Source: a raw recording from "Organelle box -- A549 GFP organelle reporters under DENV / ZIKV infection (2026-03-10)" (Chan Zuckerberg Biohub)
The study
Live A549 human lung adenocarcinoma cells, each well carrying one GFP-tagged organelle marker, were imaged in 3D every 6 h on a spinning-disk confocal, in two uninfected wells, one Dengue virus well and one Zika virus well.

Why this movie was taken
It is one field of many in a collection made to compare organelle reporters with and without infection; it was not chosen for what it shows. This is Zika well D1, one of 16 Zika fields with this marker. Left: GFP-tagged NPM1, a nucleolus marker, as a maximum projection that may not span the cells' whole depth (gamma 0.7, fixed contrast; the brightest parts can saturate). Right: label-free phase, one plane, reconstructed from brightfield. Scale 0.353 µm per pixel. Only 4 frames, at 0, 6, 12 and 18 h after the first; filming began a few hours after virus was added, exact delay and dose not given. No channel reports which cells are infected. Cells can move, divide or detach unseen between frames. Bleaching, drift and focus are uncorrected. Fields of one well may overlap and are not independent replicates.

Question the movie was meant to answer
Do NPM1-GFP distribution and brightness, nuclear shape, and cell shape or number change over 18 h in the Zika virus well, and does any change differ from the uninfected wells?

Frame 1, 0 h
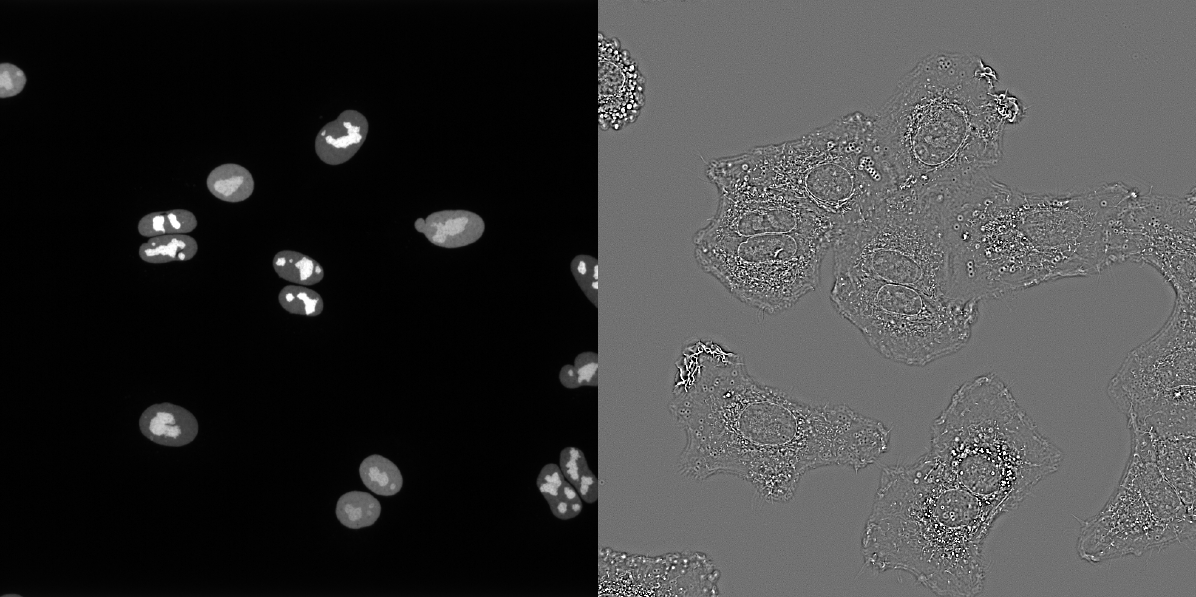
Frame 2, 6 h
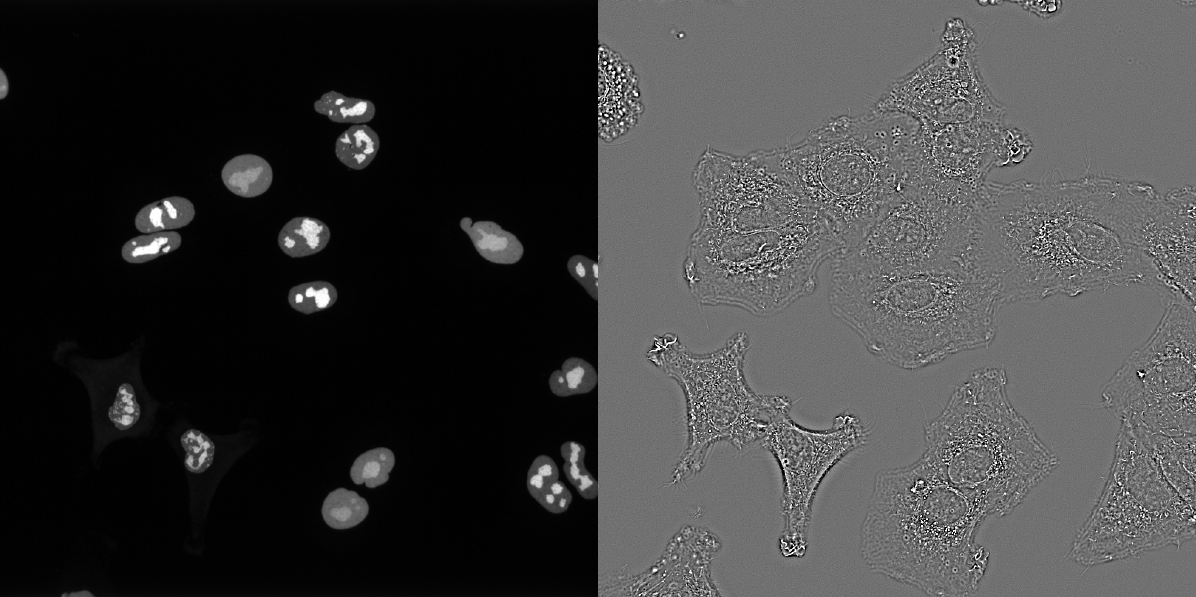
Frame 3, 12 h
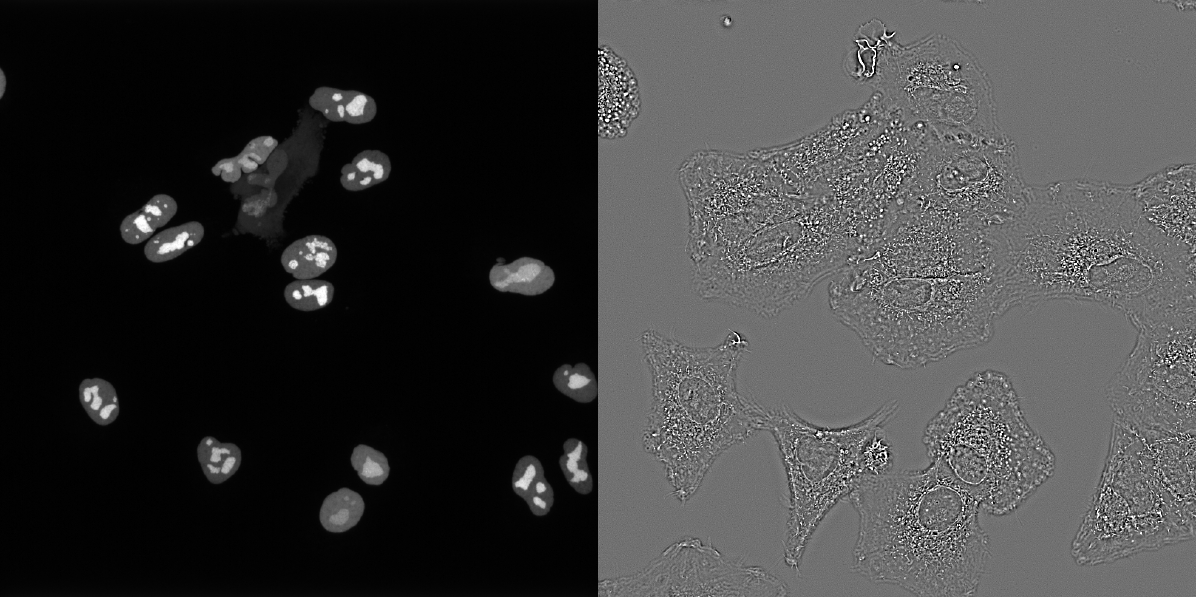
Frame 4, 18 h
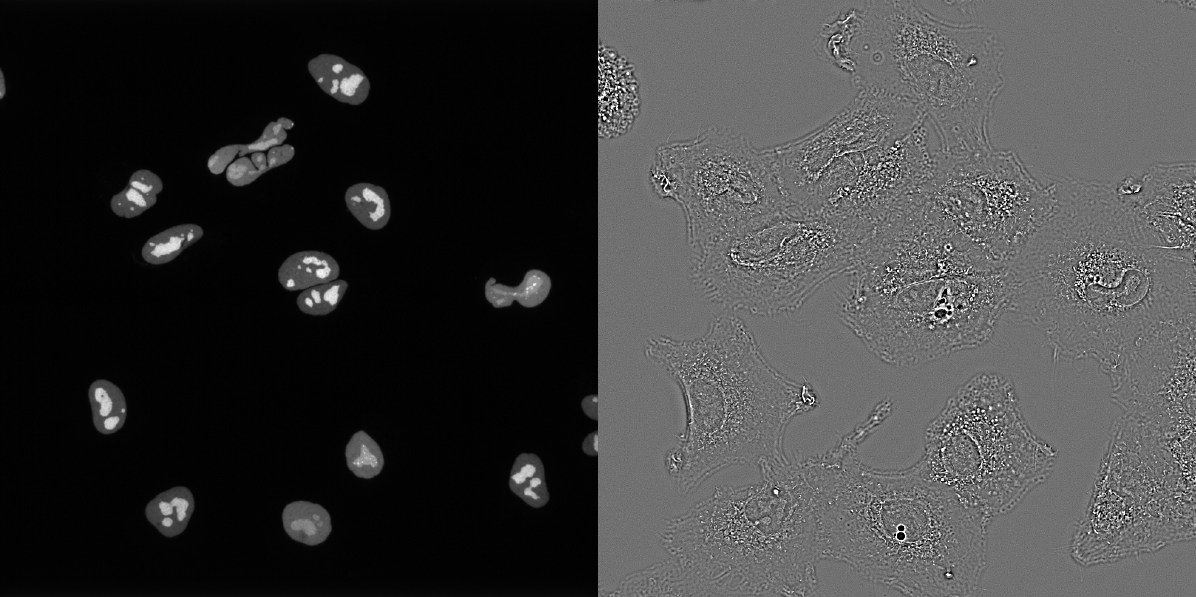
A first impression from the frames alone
One of two probable sister nuclei fails to hold NPM1, then recovers within 6 h while staying fragmented. Seen: at 12 h NPM1 fills an elongated cytoplasm around dim fragments, while the adjacent lobed nucleus keeps its signal; by 18 h the pool is gone and both nuclei look about equally bright. The lower daughters at 6 h act as an internal reference, because both show the same faint cytoplasmic pool at once, as expected for early G1. A one-sided pool is harder to explain by mitotic exit alone. Inference: envelope rupture and repair, or faulty envelope assembly around missegregated chromosomes, in one daughter. A similar pool cleared in an uninfected cell with a lobed nucleus, so Zika is not required.

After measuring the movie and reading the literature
One of two adjacent lobed nuclei briefly leaks
In one pair of neighbouring cells, probably sisters, one misshapen nucleus has its nucleolar protein spilled through its cell body at 12 h while the other does not, and by 18 h both nuclei are about equally bright, which fits a temporary failure of the nuclear wall that also seems to occur in uninfected cells.

What cannot be tested comes first: with frames six hours apart and no DNA or import marker, neither the division nor the opening of the envelope was filmed. Kinship, cause and timing are inferred from one pair of cells.

A sealed nucleus keeps NPM1 inside. At 6 h the upper cluster holds one round nucleus; at 12 h two heavily lobed nuclei stand there. One is bright (0.25-0.27) with cytoplasm at background. The other is dim in three sampled lobes (0.09-0.10) and NPM1 fills its cell at about 0.044. By 18 h no pool is found and the nuclei are nearly equal (0.222, 0.215), still lobed. The first reader's observation is correct in 1 of 1 pair.

Ordinary early G1 fits poorly: 4 of 4 young-looking pairs have pools on both sides, at most two-fold apart, against about 25-fold here. Only one of those pairs has its mother seen a frame earlier.

The best comparison is one uninfected cell. In uninfected1_7 a lobed nucleus holds NPM1 at 0 h, leaks at 6 h and has refilled at 12 h. The lobes match well from 6 to 12 h; the link from 0 h rests on position, granular cytoplasm and total signal. A second uninfected nucleus clears a weak pool, with no earlier frame. Zika is therefore not needed; whether it changes frequency is unknown.

I favour rupture and repair (about 50%) over an envelope never sealed since mitosis (about 32%). The granular nucleolus of the dim nucleus, unlike the compact ones in the uninfected leaky nucleus, favours the second. Separate mothers stay possible (about 10%): projected signal rises 1.7-fold from 6 to 12 h, more than in the first frame after two other divisions in this field, although those pairs later approach it.

The maximum projection can exaggerate the dimness of a lobe and makes totals approximate, but cannot create a cell-shaped pool in one cell only.

There is no source paper. The nearest paper I opened scores interphase ruptures by loss and return of a nuclear reporter (PMC8657813). Nuclear blebs that form within hours of mitosis and then rupture (PMC13761373) and curvature that weakens the lamina in A549 (PMC8928808) are also known. What remains is the contrast between two adjacent lobed cells, seen once. Lobes dimming together is not a rule: another lobed nucleus has unequal lobes. This is a clean example of a known behaviour, worth dense filming but modest in interest.

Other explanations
1. Envelope never properly sealed in one daughter since mitosis (about 32%). For: granular nucleolus, thin strands between lobes, apparent division less than 6 h before. Against: the neighbour is fully loaded and 4 of 4 young pairs are two-sided.
2. Nuclei from different mothers, one of them in mitotic exit (about 10%). For: 1.7-fold rise in projected signal. Against: nucleus matching fits one division; both have low-contrast nucleoli like the 6 h nucleus.
3. Ordinary early G1 (about 4%). Against: one-sidedness, lobed shape.
4. Dying cell, Zika-driven NPM1 relocation or other (about 3% together). Against: no pool at 18 h; similar events in uninfected wells. With 1 event in the Zika well and no infection marker, a Zika contribution cannot be measured.
5. Imaging artefact (about 1%). A maximum projection that misses depth could make the lobes look too dim and can overlay cells, but cannot create a cell-shaped pool. Gamma was inverted and no frames were averaged. Only 4 frames exist, so sparse sampling could hide repeated leaks.

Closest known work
NEAREST OPENED: PMC8657813: interphase envelope ruptures in HT1080 cells scored by NLS reporter loss to cytoplasm and return, imaged every 5 min for 16 h. Same: leak and refill. Left as new: only the contrast between two adjacent, similarly lobed probable sisters, in one pair; the passages read do not compare sisters.
- PMC13761373 (opened): mouse fibroblasts with NLS-GFP; blebs typically form within 12 h after mitosis and precede repeated ruptures. Differs: species, reporter, blebs rather than whole-nucleus lobing.
- PMC8928808 (opened): high curvature dilutes lamin B, including in A549, and favours rupture. Differs: live rupture and repair in sister cells not in the passages read.
- PMC11123513 (opened review): shared machinery for mitotic reassembly and rupture repair; cites Vargas 2012.
- PMC3342953 (Vargas 2012) and PMC5057282 (Hatch and Hetzer 2016): not in the open collection; known by title only.
- PMC5569077 (abstract only): trailing chromatids delay nuclear envelope reassembly; supports rival 1 in principle.
- PMC5180086 (abstract only): Zika causes mitosis abnormalities in neural progenitors; no leak mentioned in the abstract.

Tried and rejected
- Early G1: same ring measurement on four young pairs: 0.0148/0.0074, 0.0332/0.0292, 0.0416/0.0438, 0.0061/0.0102. The uninfected2_11 6 h masks caught only nucleolar cores, so only ring values were used; the very dim uninfected2_11 12 h pair returned nothing and was left out.
- Zika as a requirement: rejected on two uninfected cells. A Zika effect on frequency: not testable.
- Blur from the bright nucleus: rejected; its free side is at background.
- New synthesis: not required, but not excluded.
- uninfected2_15 lobed nucleus at 0 h: nucleus/cytoplasm ratio about 16 and pool 0.012, so this is a weak or late leak at best, or residual early G1.
- uninfected2_11 18 h weak pool: smooth oval nucleus, not counted.
- Pool screen also flagged frame-bottom background in most frames; ignored.
- Corrected on review: my first draft said the uninfected1_7 lobes match at all three times; they match well only from 6 to 12 h. It also omitted the 1.7-fold signal rise and the unequal lobes of uninfected2_15.

